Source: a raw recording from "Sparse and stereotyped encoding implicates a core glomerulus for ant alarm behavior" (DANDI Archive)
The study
The authors image odour-evoked calcium responses in the antennal lobe, the brain's first smell centre, of living clonal raider ants (Ooceraea biroi). They ask how alarm pheromones are represented across its glomeruli, and how alike this is between individuals. Other recordings use other alarm pheromones, general odorants or paraffin oil (negative control).

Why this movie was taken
It is one recording of the unilateral alarm pheromone set, not chosen for what it shows. A worker 97-104 days into adulthood received 3% 4-methyl-3-hexanol from 2.3 to 7.3 s. Olfactory sensory neurons express GCaMP6s (brighter when calcium rises); their axons end in the glomeruli. Right antennal lobe; up is lateral, right is anterior, though the picture may be rotated or mirrored. Left: fluorescence, dim planes brightened. Right: rise over the first two volumes, black 0% or less, white +284%; falls are not shown. Both are maximum projections of 8 of 33 planes (35-140 µm deep), so depth is lost. Sideways shifts were corrected; depth drift and bleaching were not, and movement can cause speckle, patches or bright edges at right. 40 volumes, about 1.2 s apart, 0 to 47.18 s; 0.385 µm per pixel.

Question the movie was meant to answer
Does fluorescence in the antennal lobe change around the odour pulse, and if so where, when and for how long?

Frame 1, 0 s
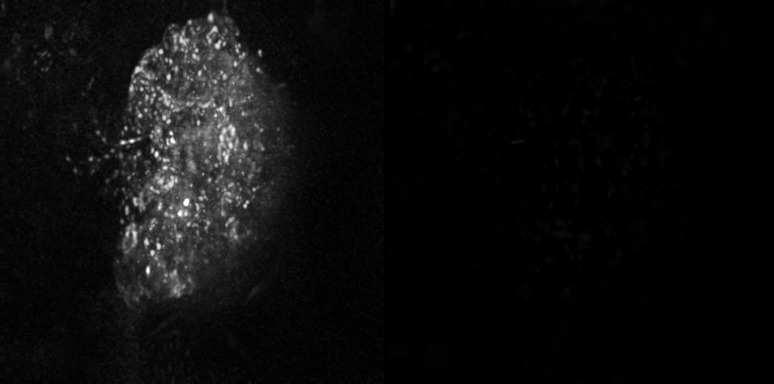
The antennal lobe is at rest, about two seconds before the alarm pheromone arrives. Olfactory sensory neurons in the antenna send their axons here and sort by receptor type into glomeruli, where they synapse onto projection neurons and local interneurons. Clonal raider ants have roughly 500 glomeruli, many serving an expanded odorant receptor family. When an odorant opens receptor channels in the antenna, spikes travel to the axon terminals and calcium enters. GCaMP6s is expressed only in these sensory neurons, so it reports the lobe's input rather than its output.

Resting GCaMP6s already outlines the lobe: a diffuse neuropil carries many bright puncta and a few ring-like profiles, probably swollen terminals and glomerular rims, though protein aggregates or autofluorescent granules could also be puncta. Thin beaded processes extend beyond one edge, probably sensory axons. Individual glomeruli are hard to separate because depths are overlaid.

The rise map is almost black, with faint scattered specks and one short streak on a beaded process, and no glomerulus-sized patch. That is expected, since this volume forms half of its own baseline; it does not prove the neurons are silent. The pulse of 4-methyl-3-hexanol will test whether input is confined to a few glomeruli or spread widely, and how long it lasts.

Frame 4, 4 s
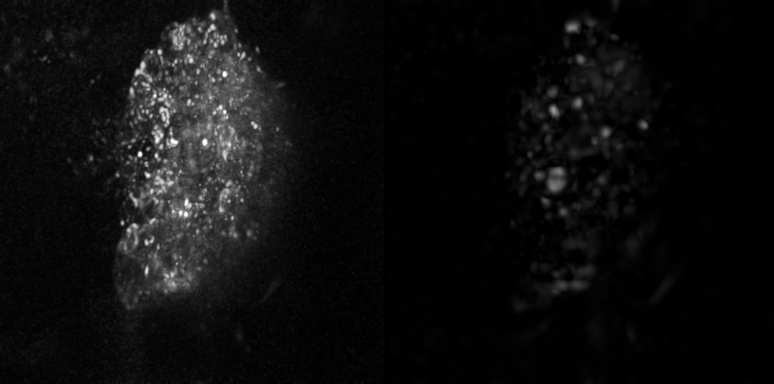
Sensory input has probably not reached the antennal lobe yet, about a second into the pulse, and the first brightening looks more like tissue movement. The rise map stays almost black up to the volume at pulse onset. Then, in one step, a rounded, glomerulus-sized patch in the middle of the lobe brightens clearly, with several smaller spots and a weak haze across the lobe. Axons sharing a receptor that detects 4-methyl-3-hexanol would converge on such a patch, and spikes from the antenna could raise GCaMP6s there within a second or so. In related work on this lobe, however, the first five volumes served as baseline because responses were typically not yet detected (PMC11265976).

The resting puncta also rearrange more in this step than in the two before it, the beaded process has largely left view, and a streak appears outside the lobe. The tissue has probably shifted in depth, so many small spots are likely puncta moving into the imaged planes. The patch lies near a ring-like profile seen at rest, and its rise hardly shows in the projected fluorescence, so movement could have produced it too. A response should hold its place as the pulse continues; movement signals should jump about or reverse.

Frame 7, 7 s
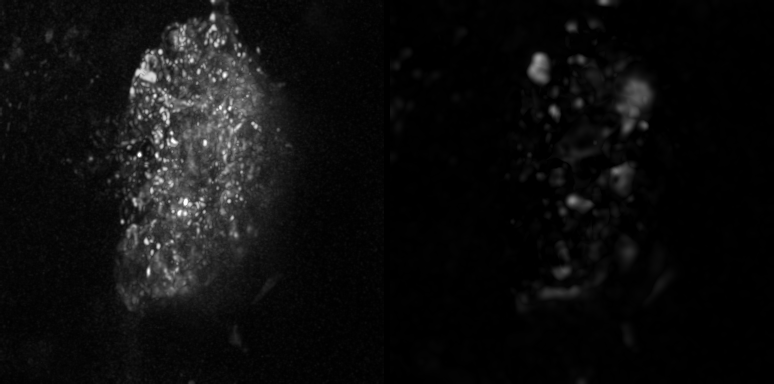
Sensory axons in a few glomeruli now appear to be taking up calcium, late in the pulse and without a matching rise across the lobe. A compact patch at the lobe's margin, only a faint spot at 5 s, grows at 6 s and fills out by 7 s, where the fluorescence itself shows a solid bright profile. A broader, softer patch near the opposite margin about doubles its rise from 6 to 7 s, to some 75% above baseline. A smaller one with a faint middle appears on the same side of the lobe, and another brightens farther in. Their glomerular size and progressive growth suggest convergent input from a few receptor types. The delay of several seconds probably combines slow odour arrival with differences in receptor sensitivity.

The central patch noted earlier held its place through 6 s but has largely faded by 7 s, with the pulse still on. The puncta return toward their resting layout in that same step, so the patch was more likely a structure displaced in depth than brief, adapting input. The newer patches strengthen as the tissue comes back, which a depth shift explains less easily, so they are the better candidates for input; whether they outlast the pulse will help decide.

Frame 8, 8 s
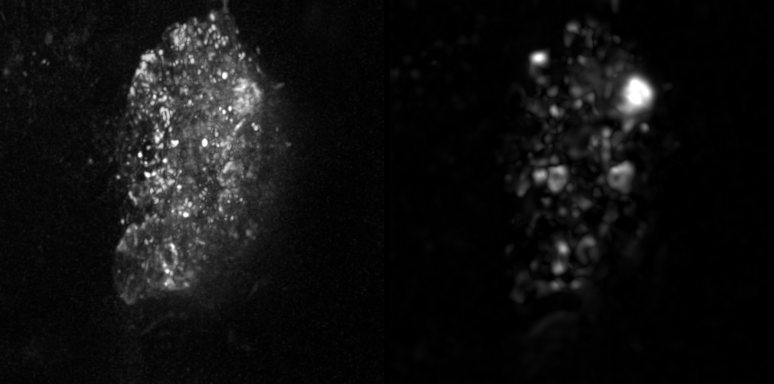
Sensory axons converging on one glomerulus near the lobe's margin now appear to be responding strongly, just after the 4-methyl-3-hexanol pulse ended. The broad, soft patch noted at 7 s stays in place and climbs from about 75% to 245% above baseline, reaching the top of the scale, and fluorescence there shows a rounded, textured profile. Growth over successive volumes at one site fits calcium building up in terminals that share a receptor. The peak outlasts the pulse probably because odour lingers around the antenna and GCaMP6s lags calcium.

The smaller patch with a dim centre nearly doubles its rise in place, making it a second, weaker candidate. The compact patch at the opposite margin contracts to a smaller but brighter spot and its solid fluorescent profile has gone. The puncta and the lobe's outline move away from their resting layout in the same step, so a depth shift may simply hide part of it, and the change does not count against input there. The central patch, by contrast, returns with a smaller neighbour just as the tissue moves off, as a displaced resting structure would. Depth movement probably explains many of the new small spots too, and may exaggerate the main rise.

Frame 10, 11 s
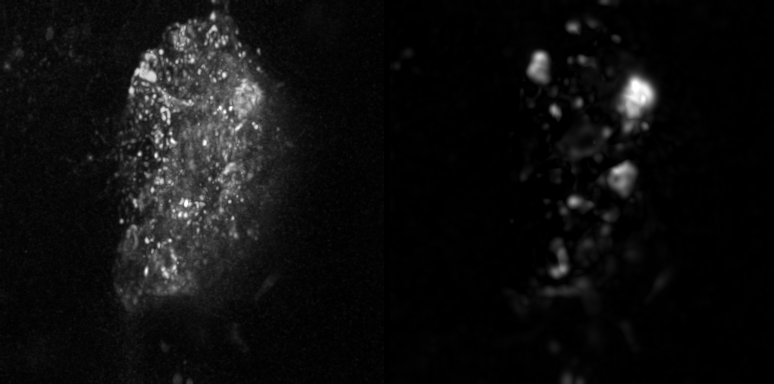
Sensory input to the strongest glomerulus peaks at about 10 s and persists at 11 s, nearly four seconds after the 4-methyl-3-hexanol ended. Between 10 and 11 s the puncta return to nearly the layout of rest and of 7 s, so this volume tests the signals close to the baseline depth. The strongest patch still stands more than 200% above baseline, almost three times its rise at 7 s, so movement cannot account for most of it. It is slightly weaker than at 10 s and breaks into lobes, perhaps as terminals begin clearing calcium, though the change of depth could also alter its texture. The dim-centred patch on the same side of the lobe keeps its place and strength, more than double its 7 s level. Odour lingering at the antenna, slow calcium clearance and GCaMP6s decay could all prolong these signals.

Most small spots vanish with the swing, and so do the central patch and its neighbour, now a pair of patches deeper in the lobe; such an abrupt, joint loss marks them as movement. The compact patch at the opposite margin instead fills out again with its solid fluorescent profile, where the lobe at rest had none. That makes it a third candidate: a responding glomerulus that moves partly out of the imaged planes when the tissue shifts.

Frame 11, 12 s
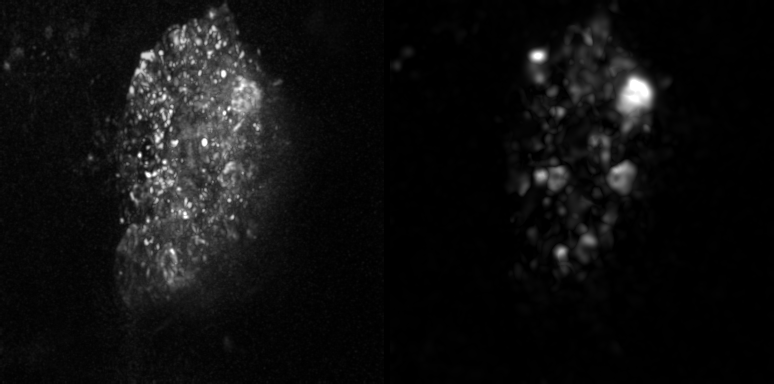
Sensory axons in the strongest glomerulus still hold raised calcium about five seconds after the 4-methyl-3-hexanol pulse. Their patch fills out again and saturates the rise scale over a wider area, so the weakening I tentatively linked to calcium clearance at 11 s was more likely a change of depth. The dim-centred patch keeps its outline and strength while the tissue around it changes, which strengthens the case for a second glomerulus with sustained, weaker input. Its dim middle may be a core with fewer sensory terminals.

The rest looks like the lobe swinging back toward its 8-10 s position: haze and small spots return, new bright puncta appear, and the compact patch at the opposite margin shrinks to an intense spot as its solid fluorescent profile shrinks. The deeper pair lost at 11 s reappears at the same time. The two behave oppositely: the pair has been bright only when the tissue sits away from its resting layout, as bright structures carried in depth would be, whereas the compact patch is fullest when the tissue is nearest rest and leaves an intense core at other times. The compact patch is therefore the more credible third glomerulus.

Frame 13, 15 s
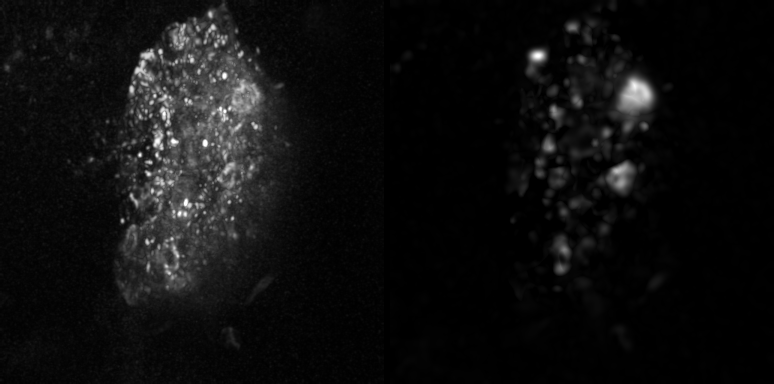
Sensory input to the strongest glomerulus may be starting to subside, nearly eight seconds after the 4-methyl-3-hexanol pulse. Its patch stays at or near saturation through 13 s, then dims modestly by 15 s without losing its outline. Terminals pumping calcium out as odour clears from the antenna would produce such a decline. The tissue shifts in the same step, but back toward its resting layout, as at 11 s, and the rise is now about a seventh lower than it was then, so some true loss of calcium is plausible. The dim-centred patch does not decline with it: it keeps nearly the same shape and strength, as would a second glomerulus with sustained input.

The deeper pair holds through 13 s, then one member vanishes and the other fades to a faint outline, its third loss when the tissue nears rest. Puncta rearrange as this happens, and a ring-shaped rise appears over a ring-like profile at the lobe's far end, so movement probably explains these changes. The spot at the opposite margin stays intense as the pair is lost, although its earlier solid profile does not return. That separates it from the pair and fits lasting input to a third glomerulus, though a partly displaced bright structure is not excluded.

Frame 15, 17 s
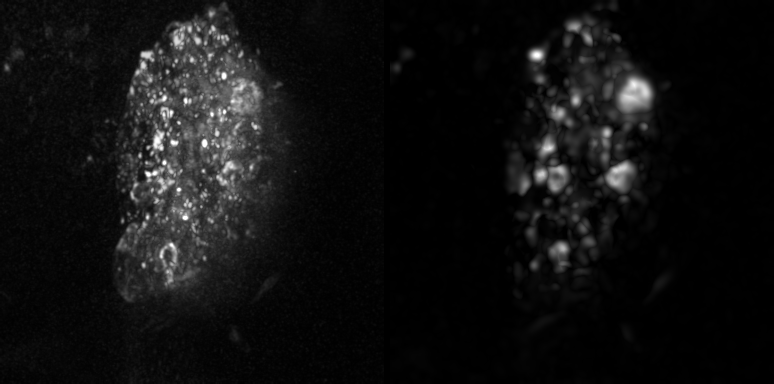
Sensory axons in the strongest glomerulus still hold raised calcium almost ten seconds after the 4-methyl-3-hexanol pulse. Their patch keeps its outline and nearly its full strength from 15 to 17 s, so the decline I suspected at 15 s has at most slowed and may have been partly a depth effect. The second, weaker glomerulus also persists in place. Such slow recovery fits odour lingering at the antenna, with continued spiking keeping calcium in the terminals, although this movie cannot measure odour clearance.

Elsewhere, a dim-centred patch deeper in the lobe, probably the pair member that had faded to an outline, strengthens over two volumes together with its small neighbour and a strip along the nearby margin. Delayed input is possible, but puncta rearrange and the far-end ring-like profile sharpens while the rise there loses its ring shape. Tissue drifting in depth therefore explains these late, scattered gains better than newly recruited receptor types.

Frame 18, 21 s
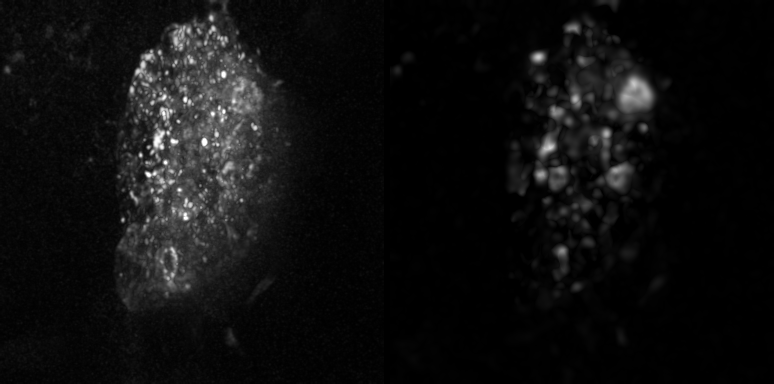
Sensory input to both candidate glomeruli is now subsiding, 10 to 14 seconds after the 4-methyl-3-hexanol pulse. The strongest glomerulus holds its outline while its rise weakens in small steps, mostly after 18 s, and remains well above baseline at 21 s. The second glomerulus weakens sooner, mainly between 17 and 18 s, and its dim middle shows again. Gradual loss at fixed sites fits terminals extruding calcium as receptor-driven spiking wanes, with GCaMP6s decay stretching the tail; this supports the recovery I only suspected at 15 s.

The spot at the opposite margin loses about a third of its rise over the same volumes, so a third glomerulus may be recovering alongside them. The deeper pair, after its smaller member peaks at 18 s, also fades by 21 s, but the puncta drift part of the way back toward their resting layout as it does so, and the pair has dimmed with each such swing before. Its fade is therefore better read as movement than as recovery. The same drift, or bleaching, could lower the other sites a little, so part of their decline may not be calcium.

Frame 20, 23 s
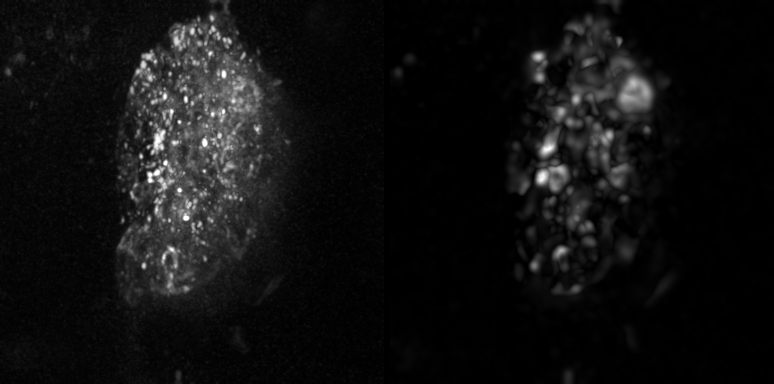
The sensory axons in the strongest glomerulus still hold raised calcium about 16 s after the 4-methyl-3-hexanol pulse. Its patch keeps its place and outline and weakens only slightly, while the second glomerulus on the same side loses more of its rise, mostly after 22 s. Different recovery rates could arise if receptors for the strongest site still detect residual odour at concentrations too low for the other. That remains a guess, because the tissue moves again in the same step.

The deeper pair reverses its earlier fade: both members strengthen by 22 s, and the smaller one keeps gaining at 23 s. Meanwhile small spots and haze spread across the lobe, puncta rearrange, and a rise follows the lobe's far-end margin. With no new odour, a depth shift explains this better than renewed input. The pair's fade at 21 s is therefore weak evidence of calcium recovery, and the second glomerulus's latest loss may also be partly positional.

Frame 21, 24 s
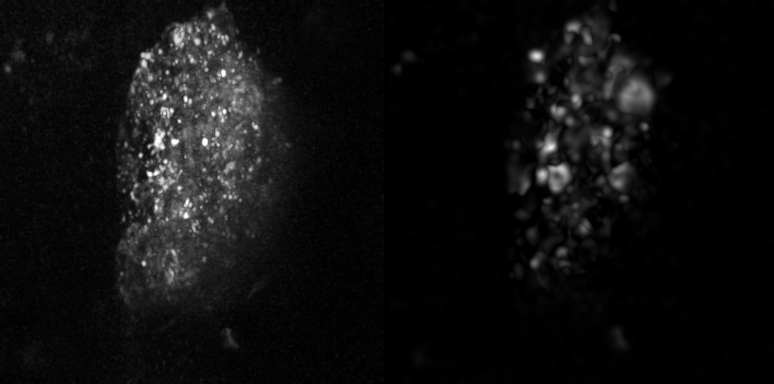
Calcium in the strongest glomerulus's sensory terminals seems to fall further, about 17 s after the 4-methyl-3-hexanol pulse. Its patch keeps its rounded outline but dims more in this one volume than over the previous few. Terminal calcium extrusion and GCaMP6s decay should give a smooth decline, so a step this size probably includes some depth shift. A narrow strip that appears beside the patch also points to displaced tissue. The second glomerulus holds its place and strength, so the faster recovery I suggested for it at 23 s is not supported.

The deeper pair now splits: the smaller member weakens while the larger, dim-centred one strengthens slightly. Meanwhile the far-end margin loses its rise, the ring-like profile there blurs, and haze across the lobe thins. These mixed changes fit the tissue moving again, and support reading the 23 s gains as positional rather than renewed odour input.

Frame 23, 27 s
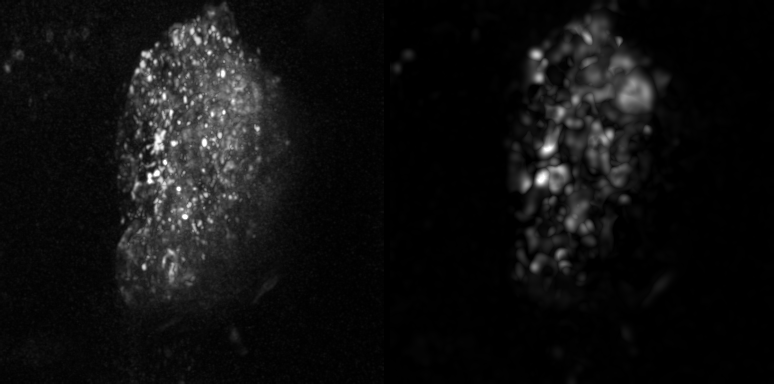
Sensory terminals in the strongest glomerulus keep raised calcium almost 20 s after the 4-methyl-3-hexanol pulse. Their patch regains a little strength at 25 s, its dim middle showing, and keeps it at 27 s, when the rise is about half its peak. With no new odour, a partial rebound supports reading the 24 s drop as largely depth shift on top of slow recovery. The second glomerulus stays in place but weakens by 27 s to a fainter, broken outline, as waning input would produce, though movement could also do this.

The deeper pair differs from 24 s: the smaller member brightens to near the top of the scale, while its larger neighbour dims only briefly at 25 s and is back to its earlier strength by 27 s. A nearby streak also stays intense, and small patches and haze spread across the lobe by 27 s as puncta rearrange. Glomeruli driven by a receptor response should not regain calcium this late and in such scattered fashion, so these gains are probably bright resting structures shifting in depth.

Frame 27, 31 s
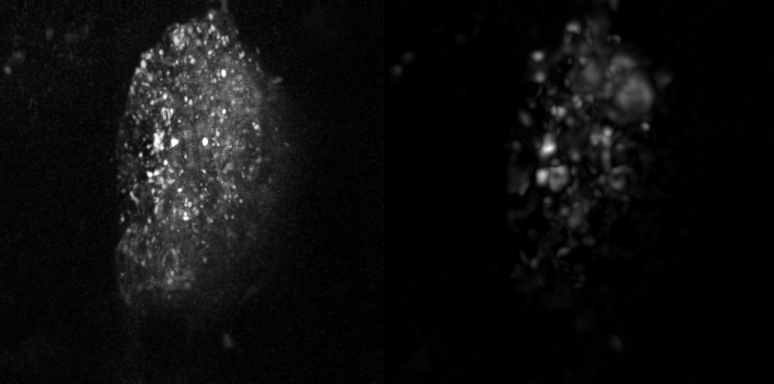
The strongest glomerulus's sensory terminals still hold some raised calcium about 24 s after the 4-methyl-3-hexanol pulse, as their slow recovery continues. Their patch keeps its place and rounded outline, losing about a fifth of its rise through 30 s and somewhat more by 31 s. The gradual early part, while the surrounding tissue is fairly steady, fits calcium extrusion and waning residual input, although bleaching would also lower it. The second glomerulus persists as a faint broken ring that flickers with the tissue but ends the interval weaker, so its input too is probably still waning.

Between 30 and 31 s, small patches and haze vanish across much of the lobe, puncta rearrange and the far-end ring-like profile dims. Such a joint loss within one volume points to another depth shift, part of the way back toward rest, supporting a positional origin for the 27 s gains. The deeper pair follows it: the smaller member fades and drops most at 31 s, while the larger holds until 30 s and then dims. With its earlier losses at 7, 11 and 15 s, whenever the tissue neared rest, this argues against even a weak, slow response in the pair.

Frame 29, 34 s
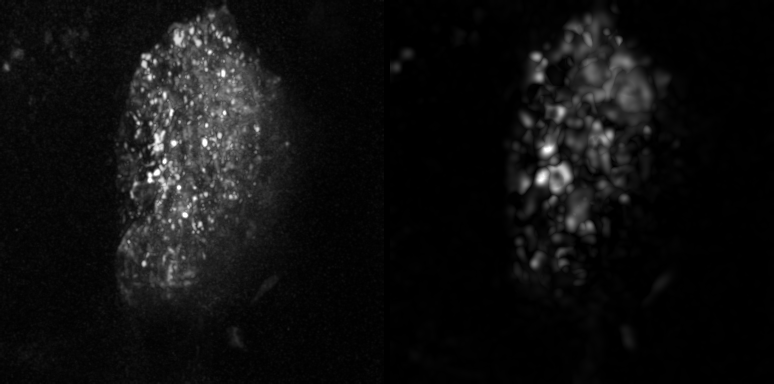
The strongest glomerulus's sensory terminals still carry a modest calcium rise about 27 s after the 4-methyl-3-hexanol pulse, but this interval shows no net recovery. Their patch strengthens slightly at 33 s and by 34 s is back to about its 31 s level, with a darker middle but the same rounded outline. The tissue swings back in depth over the same volumes, so a small positional gain could hide continuing calcium extrusion. The second glomerulus's broken ring dissolves into fragments by 34 s, only about a third above baseline, and can hardly be followed as a separate calcium signal.

Both members of the deeper pair strengthen, the larger becoming a sharp ring, while small spots spread across the lobe. Puncta rearrange, the far-end ring-like profile breaks up, and an elongated structure appears outside the lobe, so this is probably another depth shift. Calcium should not rebound without new odour, so the pair again behaves as displaced resting structures.

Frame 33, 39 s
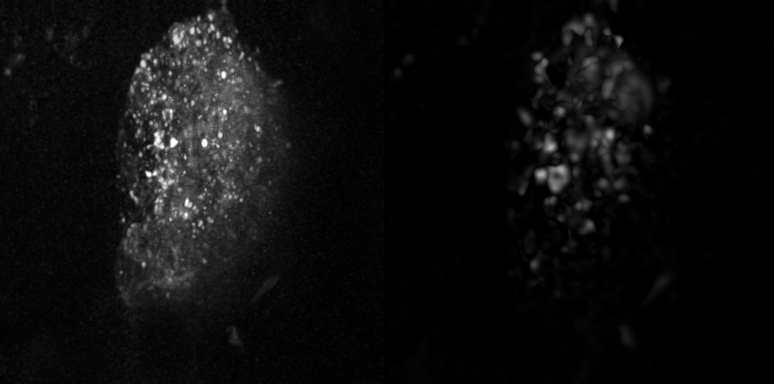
The strongest glomerulus's sensory terminals continue their slow recovery from 34 to 38 s, then their rise drops in one larger step at 39 s, about 31 s after the 4-methyl-3-hexanol pulse. From 34 to 38 s the lobe's puncta largely hold their places, although an elongated structure outside it moves, and the patch loses about a sixth of its rise. Gradual loss in a fairly steady lobe is what calcium extrusion and fading residual input should produce, and the pace fits a recovery with a time constant of roughly 20 s since the peak. What remains of the second glomerulus also sinks over these volumes, toward its baseline.

The deeper pair hardly changes meanwhile, as displaced resting structures would, so bleaching or drift shared by the whole lobe does not easily explain the loss. Both members then dim at 39 s, the larger keeping its outline. Haze and many small spots fade in that same volume and puncta rearrange, so the joint drop is probably another depth shift. The size of that last step cannot be read as calcium.

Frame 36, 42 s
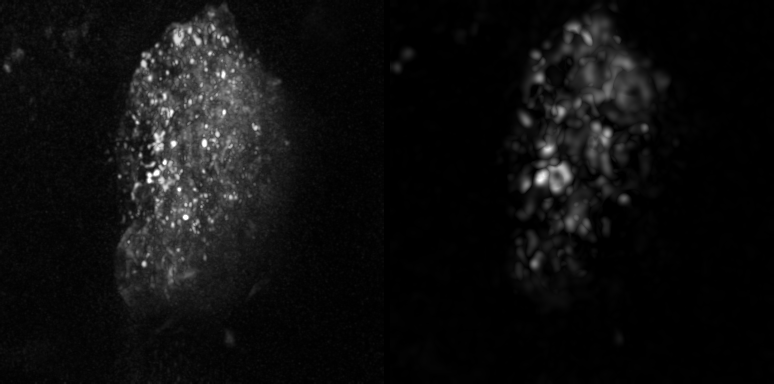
Sensory terminals in the strongest glomerulus show no new calcium event about 33 to 35 s after the 4-methyl-3-hexanol pulse. Their rise is about as faint at 40 s as at 39 s, then recovers only slightly by 42 s as a weak ring with a darker middle; the ring may be the rim of the same glomerulus cut at a different depth.

The deeper pair dips in step at 40 s and then brightens sharply by 41 s, its smaller member strong again at 42 s. Haze and neighbouring patches return over the same volumes, puncta rearrange and the elongated structure outside the lobe fades. This joint reversal fits tissue swinging back in depth, and it allows a comparison: by 42 s the pair is back at its 38 s strength, but the glomerulus regains only a small part of what it lost and stays about a quarter below its 38 s level. Much of the 39 s step therefore masked a real, continuing loss of calcium. The faint remainder is about a fifth of the 10 s peak, and the second glomerulus has almost reached baseline.

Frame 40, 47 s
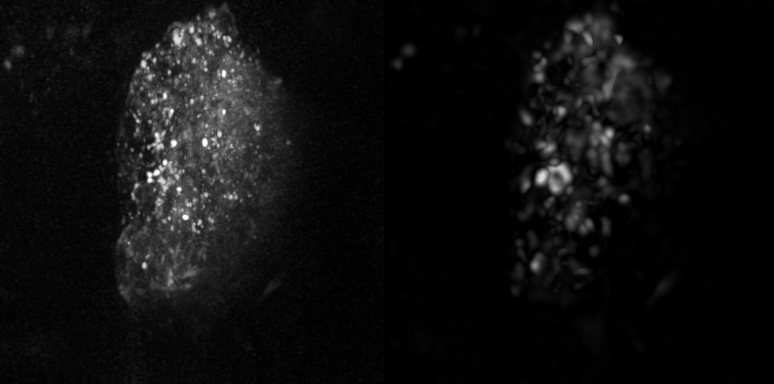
Sensory terminals in the strongest glomerulus have lost almost all their raised calcium by the end of the recording, about 40 s after the 4-methyl-3-hexanol pulse. Their weak ring persists at 44 s, then fades by 45 s and is only a faint haze at 46 and 47 s. The tissue lurches at 45 s, but the surrounding pattern of patches then largely returns to its 42-44 s arrangement while the glomerulus stays dimmer. That makes a last phase of calcium clearance plausible, although a strip sharpening beside it shows that the match in depth is imperfect. The second glomerulus is back at its baseline.

The deeper pair stays bright, its larger member gaining slightly as the smaller ends a little dimmer, with no odour to drive it; displaced resting structures still explain this best. The spot at the opposite margin is faint, having faded over the same tens of seconds as the strongest glomerulus.

Overall, the movie best supports sparse input: one strong glomerulus, a weaker second and a probable third at the opposite margin, rising late in the pulse, the strongest peaking at about 10 s, and all recovering over tens of seconds. Movement distorts their size and steps but does not explain this shared rise and fall.

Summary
Sensory neurons in the ant's antenna send axons to the antennal lobe. Axons sharing a receptor generally converge on one glomerulus, so terminal GCaMP6s reports the odour input each glomerulus receives. Before the 4-methyl-3-hexanol pulse (2.3 to 7.3 s) the lobe showed resting puncta but no glomerulus-sized rise. From about 6 to 7 s a glomerulus near one margin gained calcium, reaching the top of the scale at 8 s and peaking near 270% at about 10 s. It fell to half by 24 to 27 s, was modest by 34 s and almost gone by 45 to 47 s. A weaker, dim-centred site on the same side, probably a second glomerulus, appeared at 7 s, held from about 8 to 17 s, then faded to baseline. A compact site at the opposite margin, probably a third, rose from 5 to 6 s and faded with the strongest. Lingering odour, continued firing, slow calcium clearance and GCaMP6s decay could all have prolonged the signals. Repeated depth shifts produced many other changes, including an inner pair still bright at 47 s.

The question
Largely yes. Fluorescence rises around the pulse, most convincingly in one glomerulus at the margin: absent at 0 s, clear from 7 to 8 s, saturated around 10 s, still strong at 11 s when the tissue lay close to its resting depth, weaker at 21 and 31 s, and nearly absent at 47 s. It begins late in the pulse and outlasts it by tens of seconds, decaying with a time constant of about 20 s. Another ant given the same odour and dose shows almost the same onset, peak and decay at a similarly placed glomerulus, with a weaker second site nearby. The lobe as a whole does not brighten together. The inner pair is not a convincing response: it vanishes at 7, 11 and 15 s, whenever the tissue nears rest. Exact onset, size and number of responding glomeruli stay uncertain, because depth shifts, possible bleaching, a two-volume baseline and overlaid planes blur them, and no paraffin-oil trial was compared.

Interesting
1. Input to the strongest glomerulus far outlasts a five-second pulse, and the tail recurs in a second ant, so it is unlikely to be only movement. Sensory neurons may keep firing, or odour may linger at the antenna. In flies, sensory axons show post-odour activity after pulses with sharp measured offsets (PMC5960692). Measuring odour with a photoionization detector while recording antennal spikes would separate these.

2. The second glomerulus has a dim middle while active (11 and 21 s), which could mean that sensory terminals crowd its rim and leave a core to other neurons. In another ant given a higher dose, the strongest glomerulus of each lobe also looks ring-like. Confidence is modest, since the optical section alone could do this. Staining sensory axons, synapses and projection neurons in the same lobe would test it.

3. The compact site at the opposite margin is full, with a solid fluorescent profile, at 7 and 11 s, when the tissue is nearest rest, and only an intense spot at most other times. Its spot fades over the same tens of seconds as the strongest glomerulus, which favours a third responding glomerulus moving in depth over a bright resting structure. Confidence is moderate, as no clear match appears in the second ant. Repeated pulses with three-dimensional registration to a calcium-insensitive marker, plus paraffin-oil trials, would decide.

